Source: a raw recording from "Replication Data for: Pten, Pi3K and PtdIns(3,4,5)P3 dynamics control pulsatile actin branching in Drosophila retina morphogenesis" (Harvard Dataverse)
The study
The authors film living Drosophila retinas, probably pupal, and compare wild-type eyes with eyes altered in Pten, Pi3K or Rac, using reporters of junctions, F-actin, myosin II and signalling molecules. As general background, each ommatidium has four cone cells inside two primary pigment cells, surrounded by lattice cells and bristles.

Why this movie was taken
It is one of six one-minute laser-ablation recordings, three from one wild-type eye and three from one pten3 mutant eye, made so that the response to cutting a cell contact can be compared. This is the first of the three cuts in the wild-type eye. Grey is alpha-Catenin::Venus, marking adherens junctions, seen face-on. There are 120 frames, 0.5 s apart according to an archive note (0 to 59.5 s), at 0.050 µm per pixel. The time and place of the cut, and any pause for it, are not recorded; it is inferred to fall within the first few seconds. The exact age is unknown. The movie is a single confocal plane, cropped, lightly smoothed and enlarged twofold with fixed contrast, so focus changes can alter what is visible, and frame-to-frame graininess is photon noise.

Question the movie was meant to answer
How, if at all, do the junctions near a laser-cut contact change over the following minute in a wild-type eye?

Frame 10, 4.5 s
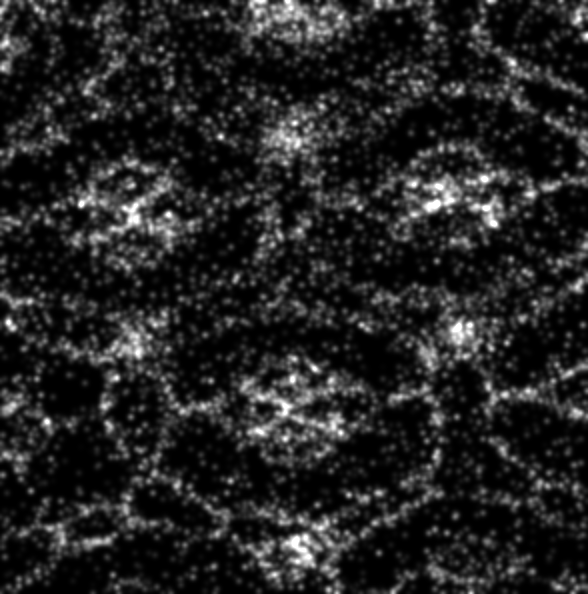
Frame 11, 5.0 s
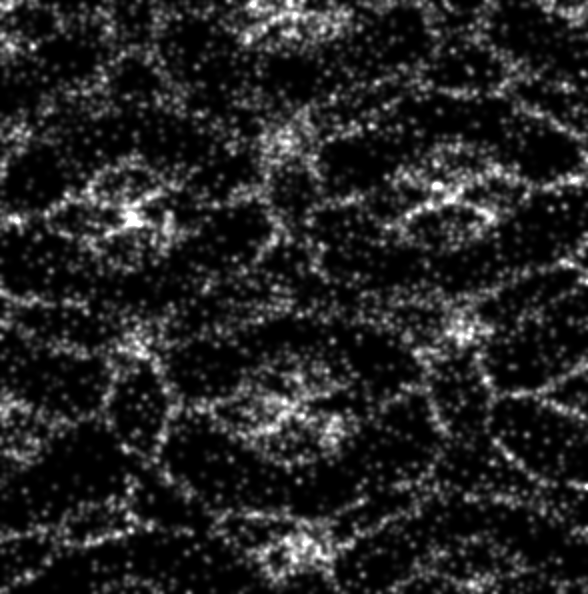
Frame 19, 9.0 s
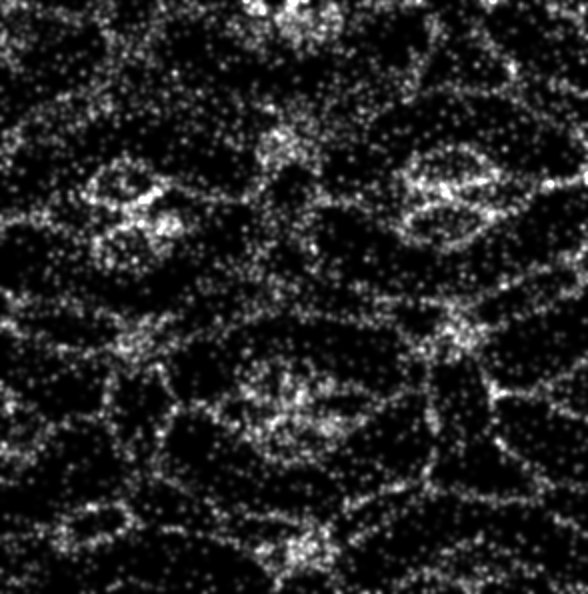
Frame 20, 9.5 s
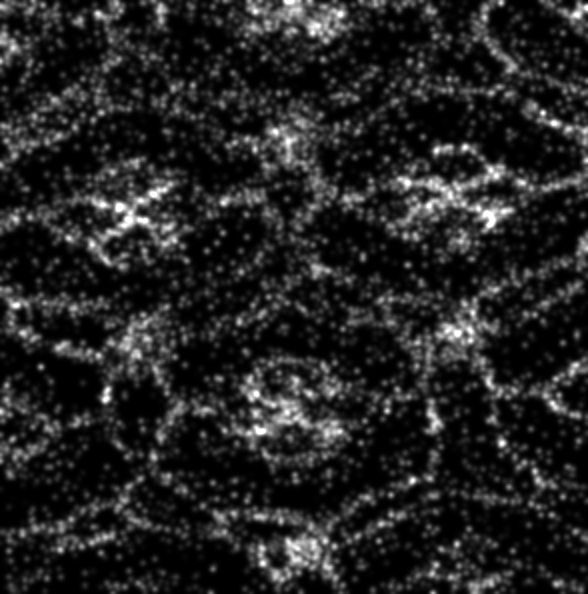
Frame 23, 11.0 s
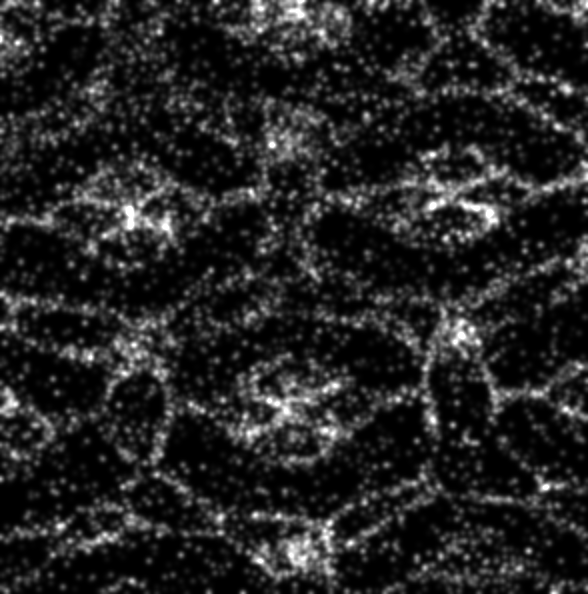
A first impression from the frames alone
The recoil has a long slow tail that a single relaxation starting from its fast beginning does not explain. Frames: the severed ends go from about 1.1-1.2 µm apart at 2 s to about 2.5 µm at 4.5 s, 3.0 at 9 s, 3.9 at 19.5 s, 4.4 at 34.5 s and 4.9 at 59.5 s. Much of the opening therefore comes well after the first burst. Knowledge: one elastic element working against one viscous drag gives a single exponential. Inference: either the junctions relax in two ways (fast elastic release, then slow cortical flow or actin turnover), or the intact neighbours keep pulling. The slow part might carry as much information about the tissue's state, including Pten/PI3K effects, as the initial speed.

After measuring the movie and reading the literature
Cut eye-cell contact opens fast, then slowly
When one contact between two cells in a living fly eye is cut by laser, the four cuts of six that opened cleanly show about a third of the opening within about one frame and the rest over tens of seconds, much as already described in the fly wing, although an unrecorded pause of about seven seconds during the cut could produce most of this shape.

First, what could not be tested: no cut time or pause is recorded, so fast mechanics cannot be separated cleanly from unseen time, and no mechanism for the slow part was imaged.

What is seen is clear. The contact between a narrow lattice cell and the triangular cell below it is intact for five frames, then its signal drops and its sides part. Width goes from about 1.25 um to 2.6 um by frame 10, 4.1 um by frame 40 and 4.8 um at the end, as the first reader measured. A single exponential starting at the cut fails in four of the six movies, all four that opened cleanly: two wild-type, two pten3; simulations for the wild-type cuts never imitate the misfit. Of the other two, one wild-type cut barely opened, and one pten3 cut opened late and gradually, against the fast-first form.

About a third of the opening is a step too fast to resolve; the rest has a constant near 20 s in three cuts and 8 s in the noisiest. But one relaxation with 4-8 s of unseen imaging fits nearly as well, and a common 7 s pause costs only one cut anything (6.6 units). The two wild-type curves still want a second timescale after the jump (12 and 17 AIC units; one WT2 band only 3.6), while both pten3 curves do not. Field drift as a clock is divided: no step in some movies, a step like a pause in others. I put a recoil that is truly not one exponential at 65%.

Could the data handling produce it? Each movie is a single plane, neither projected nor averaged in time, and my final fit does not smooth in time. Consecutive frames differ by similar amounts in all six movies, so none is duplicated. An unrecorded gap remains possible. Uncut cells are not perfectly still: widths change by up to 0.42 um/min, against late tails of 1.3-1.5 in wild type but only 0.6-0.9 in pten3, so the pten3 tails are less secure.

The nearest work I opened, in the pupal wing, reports the same failure of a single exponential and nearly the same constants, under 1 s and about 20 s (PMC10843330). An earlier fly-eye study fitted only initial speed (PMC5443664). The source paper was not available. What is left as new is the tissue. Discrete phases, a distributed power-law relaxation and active pulling are not separated, and with one eye per genotype nothing follows about Pten.

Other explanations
1) Unrecorded pause at the cut plus one relaxation (about 0.35). For: one-frame jump; best pauses 6.8, 7.4, 8.2, 3.9 s; sufficient in both pten3 cuts; field steps implying 4.2+/-1.9 s (WT1 x), 9.1+/-3.0 and 3.7+/-1.0 s (WT2), 8.2+/-4.3 s (WT3 y), 5.3+/-1.6 s (pten3-3 x). Against: 12-17 AIC misfit in WT cuts; zero or opposite-sign steps in pten3-1, pten3-2, WT3 x and WT1 y. The drift clock is not decisive: drift is unsteady before the cut and in some movies includes recoil.
2) Distributed relaxation in a frictional cell network (power law or stretched exponential) rather than two phases: not excluded. Power law (exponent 0.25-0.29) beats the double exponential in WT2 (-218 vs -210), nearly equals it in pten3-1 (-79 vs -82), loses in WT1 (-270 vs -289) and pten3-3 (-5 vs -52).
3) Active pulling or actin turnover: untestable here (no myosin or actin channel, no inhibitor).
4) Drift, focus or bleaching: uncut widths change by up to 0.42 um/min, so part of the tail, especially in pten3, may be background change; they cannot supply the WT tail of 1.3-1.5 um/min. Mean intensity falls about 5% in WT1 but about 11% in pten3-1.
5) Geometry: width is taken at fixed rows, not between exact vertices, so wall straightening contributes and fractions are approximate.

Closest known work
PMC10843330 (opened), pupal wing, eLife 2023, is the nearest. Same: a single exponential cannot account for displacement after ablation; fast (<1 s) plus slow (about 20 s) double exponential, two Kelvin-Voigt elements in series; the slow part accounts for most of the time course; core PCP genotype changes only the fast part. Differs: wing, 3-4 cells cut in a line, 0.09 s frames, stated 0.67 s shooting time. Left as new: only the tissue (retina, single lattice contacts).
PMC5443664 (opened): Drosophila eye contact ablation, opening distance over time. Differs: linear fit to the first 10 points for initial speed; cone and primary pigment cell contacts; no slow-phase passage among those read.
PMC10366990 (opened with search words only): recoil protocol; no match for 'exponential', 'pause' or 'delay'.
PMC4775222 (not opened): ablation in embryo axis elongation, about interface tension.

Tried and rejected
Ridge tracking blurs the first frames and gave apparent fast constants of 0.8-3 s; replaced by a direct fit without temporal smoothing. The first version of that fit fell into wrong minima (WT1 '1' and '1J'; WT2 '1L' and 'P'); discarded and refitted with bounds. Per-frame two-line fits were too noisy, with WT2 locking on to the faint central remnant. pten3-2 tracking failed on that remnant. Patch drift errored and was redone. Field drift as a clock for the pause gave mixed results. Missing pten3 and late-tail controls were added; the two pten3 'cone group' pairs there locked on to one line (width 0.1 um) and are not used. The sites of earlier cuts still shift (WT2 old site +0.63 um/min, WT3 old site +0.52), unexplained. Cannot be run: a recorded cut time, faster imaging, Rho-kinase inhibition.

